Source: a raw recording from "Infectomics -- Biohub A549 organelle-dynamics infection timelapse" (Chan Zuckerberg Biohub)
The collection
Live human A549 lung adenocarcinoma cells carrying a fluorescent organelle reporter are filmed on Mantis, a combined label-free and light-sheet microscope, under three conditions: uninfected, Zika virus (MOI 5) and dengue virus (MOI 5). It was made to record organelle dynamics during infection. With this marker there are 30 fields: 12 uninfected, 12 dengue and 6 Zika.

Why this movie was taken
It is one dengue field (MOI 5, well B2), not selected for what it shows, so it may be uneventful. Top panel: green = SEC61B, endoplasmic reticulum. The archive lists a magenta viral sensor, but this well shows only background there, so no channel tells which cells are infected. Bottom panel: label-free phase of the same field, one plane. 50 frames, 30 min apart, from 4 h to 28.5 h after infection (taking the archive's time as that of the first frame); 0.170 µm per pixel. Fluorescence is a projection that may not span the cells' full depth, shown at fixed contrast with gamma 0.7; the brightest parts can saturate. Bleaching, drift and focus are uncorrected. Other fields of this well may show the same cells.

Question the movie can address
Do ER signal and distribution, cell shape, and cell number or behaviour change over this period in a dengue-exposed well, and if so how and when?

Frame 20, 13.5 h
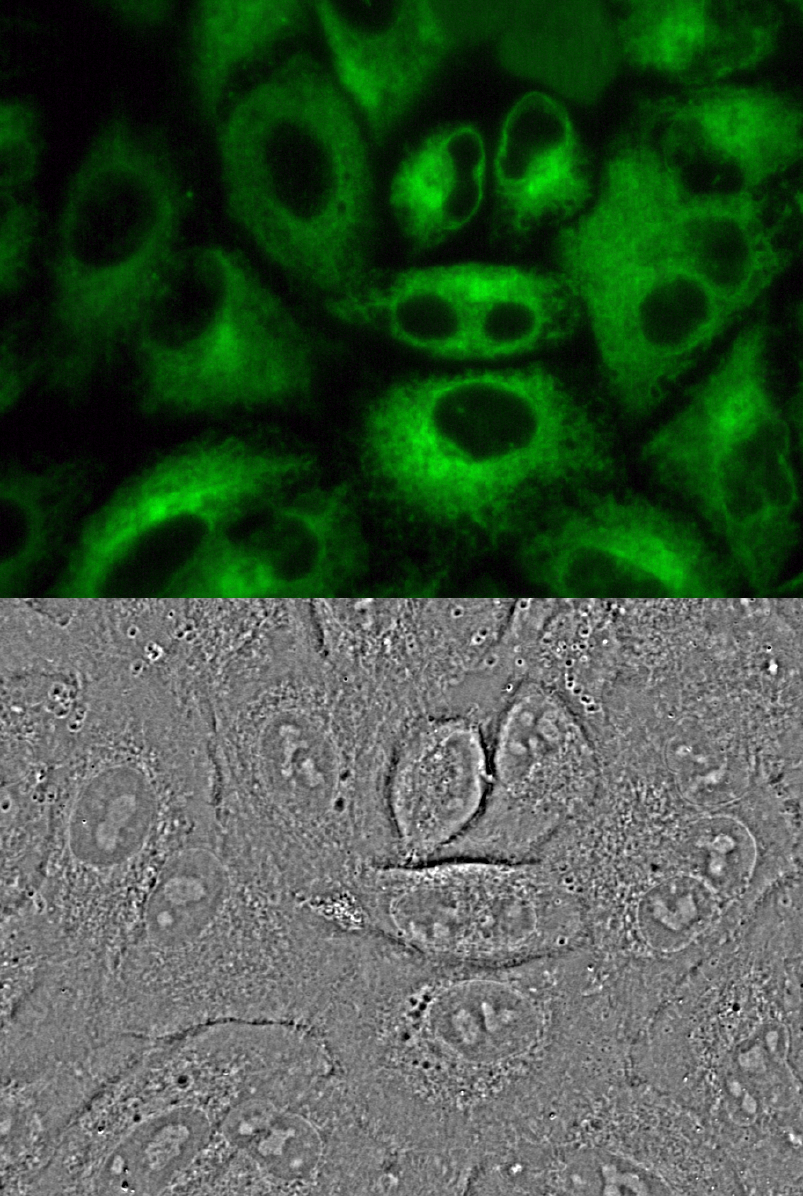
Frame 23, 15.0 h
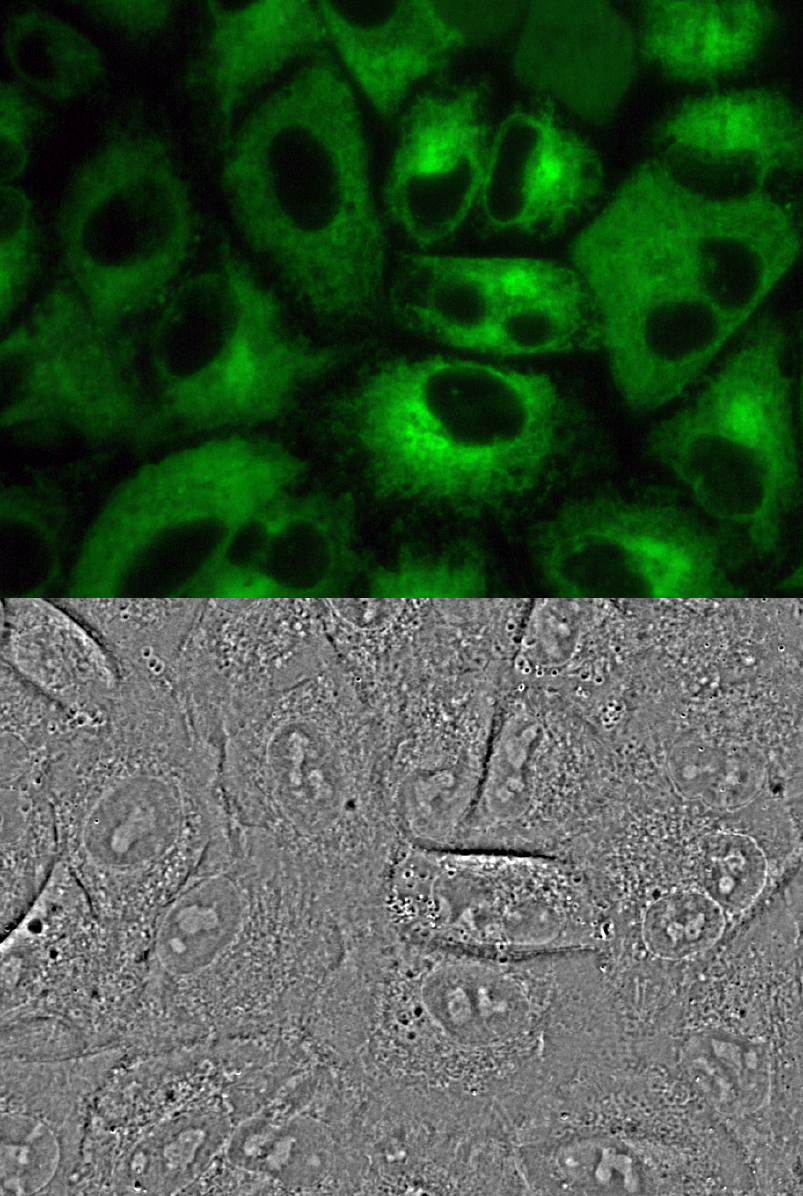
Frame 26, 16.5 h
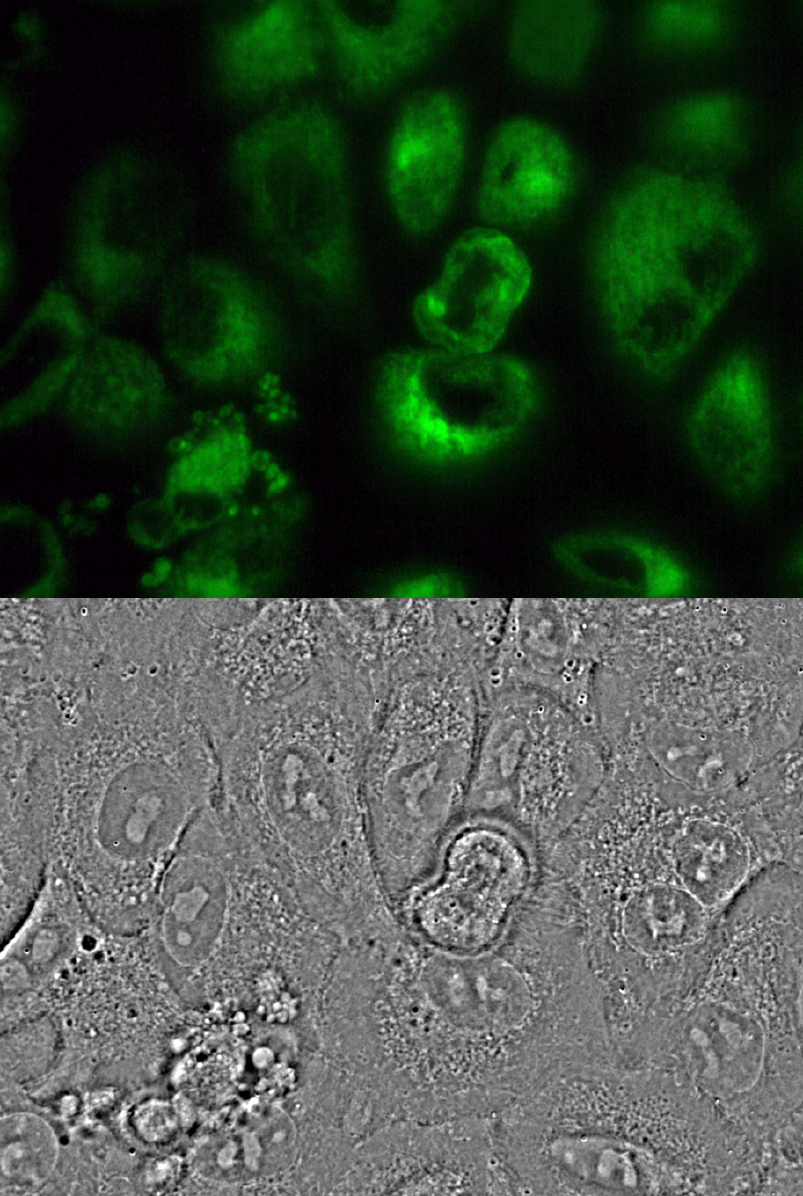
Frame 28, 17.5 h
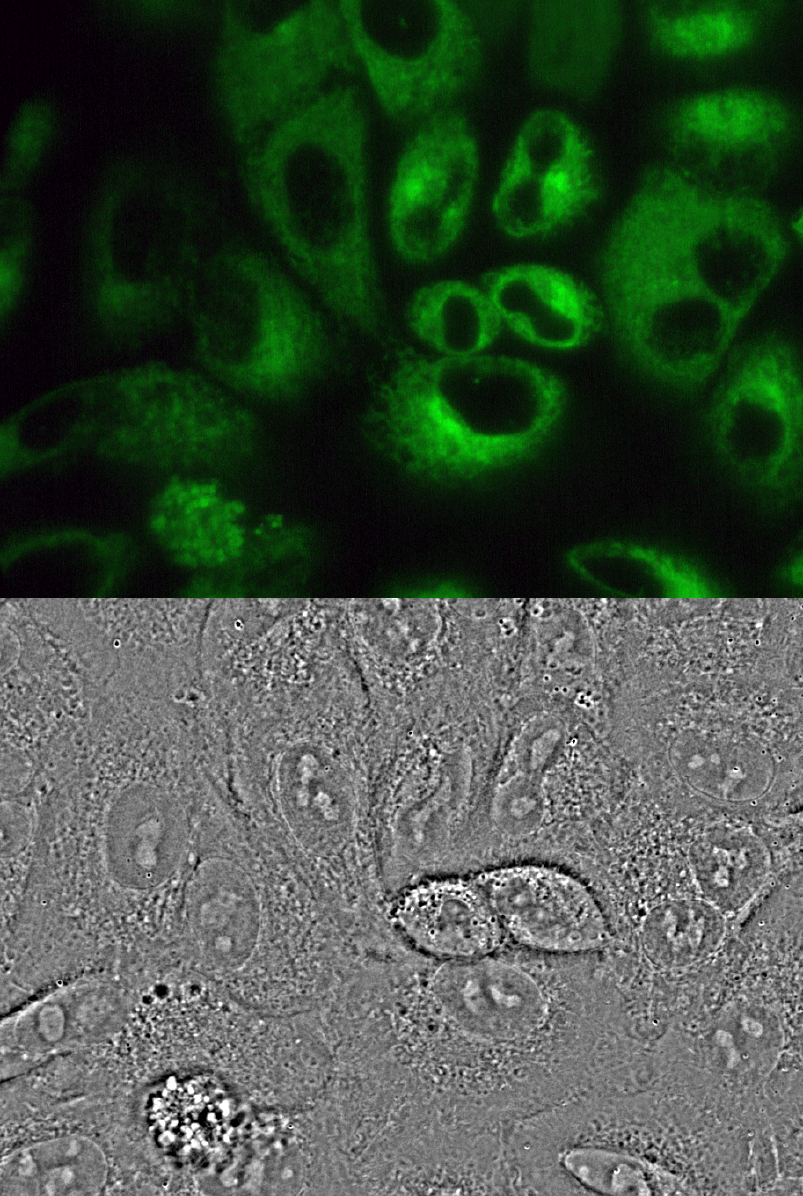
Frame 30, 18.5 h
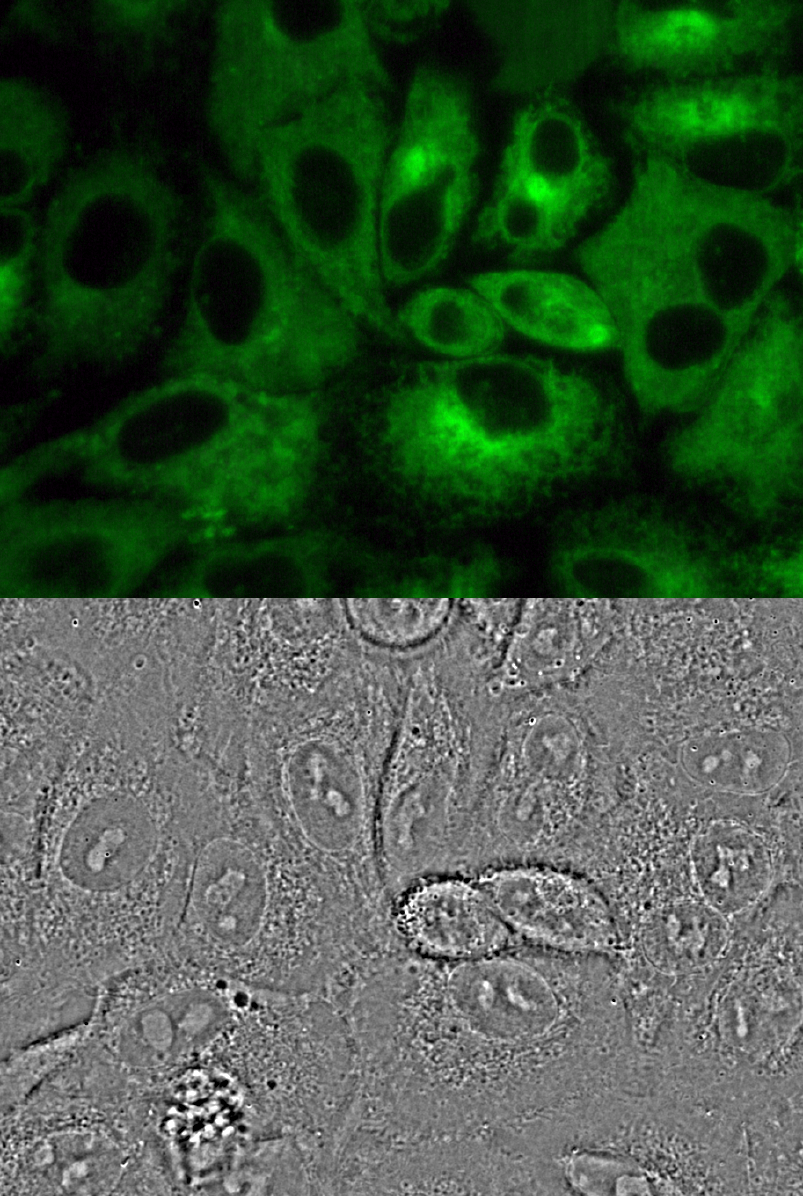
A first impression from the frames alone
Cells switch one by one from reticular ER to a smooth, even SEC61B field, and several later die. Seen: at 13.0 h the binucleate neighbour has a lacy ER edge and a juxtanuclear density. By 13.5 h its SEC61B is an almost featureless sheet reaching a crisp margin, with a weak nuclear rim, and it stays so until the cell blebs at 23 h. The lower right-edge cell loses its density to an even field by about 19 h and blebs at 25 h. The elongated lower-left cell also looks smooth by about 15 h and is dead by 16.5 h. Focus alone fits poorly, because at 15.0-15.5 h the flanking cell next door is sharply reticular in the same projection. Nuclei stay dark, which argues against the fluorescent tag being cut free, since a small soluble tag would enter nuclei. Inference: ER tubules may be replaced by densely packed sheets or vesicles below resolution, possibly viral membrane. If so, the smooth state, rather than the bright juxtanuclear focus, may be the pre-death ER state. The compact daughters and upper-left cells also look fairly smooth late but survive, so smoothness cannot be sufficient within this window.

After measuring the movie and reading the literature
Dengue-exposed cells' ER suddenly evens out before death
In dengue-exposed wells four clear cells lost their net-like, centre-heavy ER pattern within 30 to 60 minutes, the marker spreading evenly to the cell edge, and all four died 2.5 to 9.5 hours later, though whether dengue causes this or it predicts death was not tested.

What is missing comes first: raw z-stacks, an ER continuity test, a per-cell infection readout in this well, and back-tracking of every death. The one count comparing infected with control fields went against a dengue excess (6, 3 and 8 strong detector hits in dengue fields, 14, 10 and 11 in controls).

The endoplasmic reticulum of an A549 cell normally forms a dense mass beside the nucleus, thinning to a lacy edge. Two cells here lose that layout almost at once: the binucleate neighbour between 13.0 and 14.0 h, mostly in the first half hour, and the elongated lower-left cell between 13.5 and 14.0 h. Marker moves rather than disappears: the core-to-median ratio falls from 3.52 to 1.83 and from 2.50 to 1.60, while total signal drops 8-10%. The flanking cell stays reticular in those frames, so focus alone is not the cause, although a limited-depth projection could exaggerate the evenness. Nuclei remain dark. The lower-left cell blebs 2.5 h later, the binucleate cell 9.5 h later.

The other named cells are weaker. The right-edge cell evens out across a focus recovery; the larger daughter and the upper-left cells are smooth but survive.

One clear case recurs in each of two further dengue movies, including a separate well, dying 7.5 and 2.5 h later. That makes 4 of 4 clear abrupt cells dying, but they were picked with their fates visible. Against a lethal reading, one milder cell became feathery again and divided, and smooth cells in C4 are alive in late frames. In three uninfected fields of one well I saw no abrupt switch, nor at 21 checked positions, but persistently smooth cells live there and the search was unblinded.

In C4 the protease sensor is nuclear in most cells, the switching cell included, many hours before the switch. The change is therefore not the onset of infection, and most sensor-positive cells did not show it.

My preferred reading is dispersal of reticular ER into unresolved membrane, perhaps a stress step. A released but nucleus-excluded tag and virus-independent calcium-driven fission remain open. The nearest opened paper, PMC9640912, reports ER expansion and reporter translocation in live dengue infection; only the abrupt change and its timing, in four cells, are left as new. No source paper exists. Four cells cannot show that the switch is caused by dengue or predicts death.

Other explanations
1) Focus, projection depth: under 10% for the two main cells (neighbour sharp in the same frames; margin newly filled). A real concern for the right-edge cell and for exact onset in B2_001000. A limited-depth projection could exaggerate evenness by omitting reticular ER at another depth, so raw stacks are needed.
2) SEC61B tag released to cytosol but kept out of nuclei: about 20%. For: even fill to a crisp edge, weak nuclear rim. Against: a small soluble product should enter nuclei (established knowledge) and nuclear signal barely rose. Construct undocumented, so not excluded.
3) Calcium-driven ER fission or stress-related pre-death fragmentation independent of virus: about 25%, overlapping the best explanation on physical form; untested.
4) Ordinary spreading or flattening with wide, even ER, as in giant uninfected cells: 10-15% for abrupt cases, likely for gradual survivors and the reverting cell.
5) Chance association with death in wells where many cells die: cannot be excluded.

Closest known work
Nearest opened: PMC9640912 (passages only): U2OS cells with a dual ER/protease reporter, DENV MOI 10, every 20 min for 20 h. Same: single-cell live ER imaging in DENV infection. Differs: reports reporter entering nuclei from about 8 h and increased ER intensity; the passages read describe no abrupt even-out or link to death. What is left as new is only the abrupt reticular-to-even change in 4 cells and its timing before death.
Not opened, abstracts only: PMC7708840, ZIKV dense tubular matrices in the central ER by super-resolution; dense ER in common, but central and no sudden switch mentioned. PMC2668765, rapid reversible ER fission in neurons after NMDA receptor stimulation; rapid whole-network change in common, different cells and trigger. PMC6971992 and PMC11721386, reviews on flavivirus and ER; no such event in the abstracts. PMC7508361, ZIKV muscle-cell death; different readout.

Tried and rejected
Texture-loss detector: 777 hits in main, 820-1015 in the others, driven by movement and focus; not specific. Contrast-loss detector: found both main events (lower-left joint rank 1; binucleate rank 11) but not the C4 event among its listed top hits, and gave more strong hits in controls (14, 10, 11 below -0.5) than in dengue fields (6, 3, 8). This does not support a dengue excess. 21 control positions inspected, mostly its hits and some chosen by eye: division, motion, overlap, focus or already-smooth cells; 0 of 21 a reticular-to-even switch. Because the detector misses at least one real case, absence in controls is unblinded inspection, not a statistical result. 'Smooth state is the pre-death ER state': rejected as a general statement, since smooth cells survive in dengue and control wells. Sensor as discriminator: uninformative, most C4 cells turn positive.

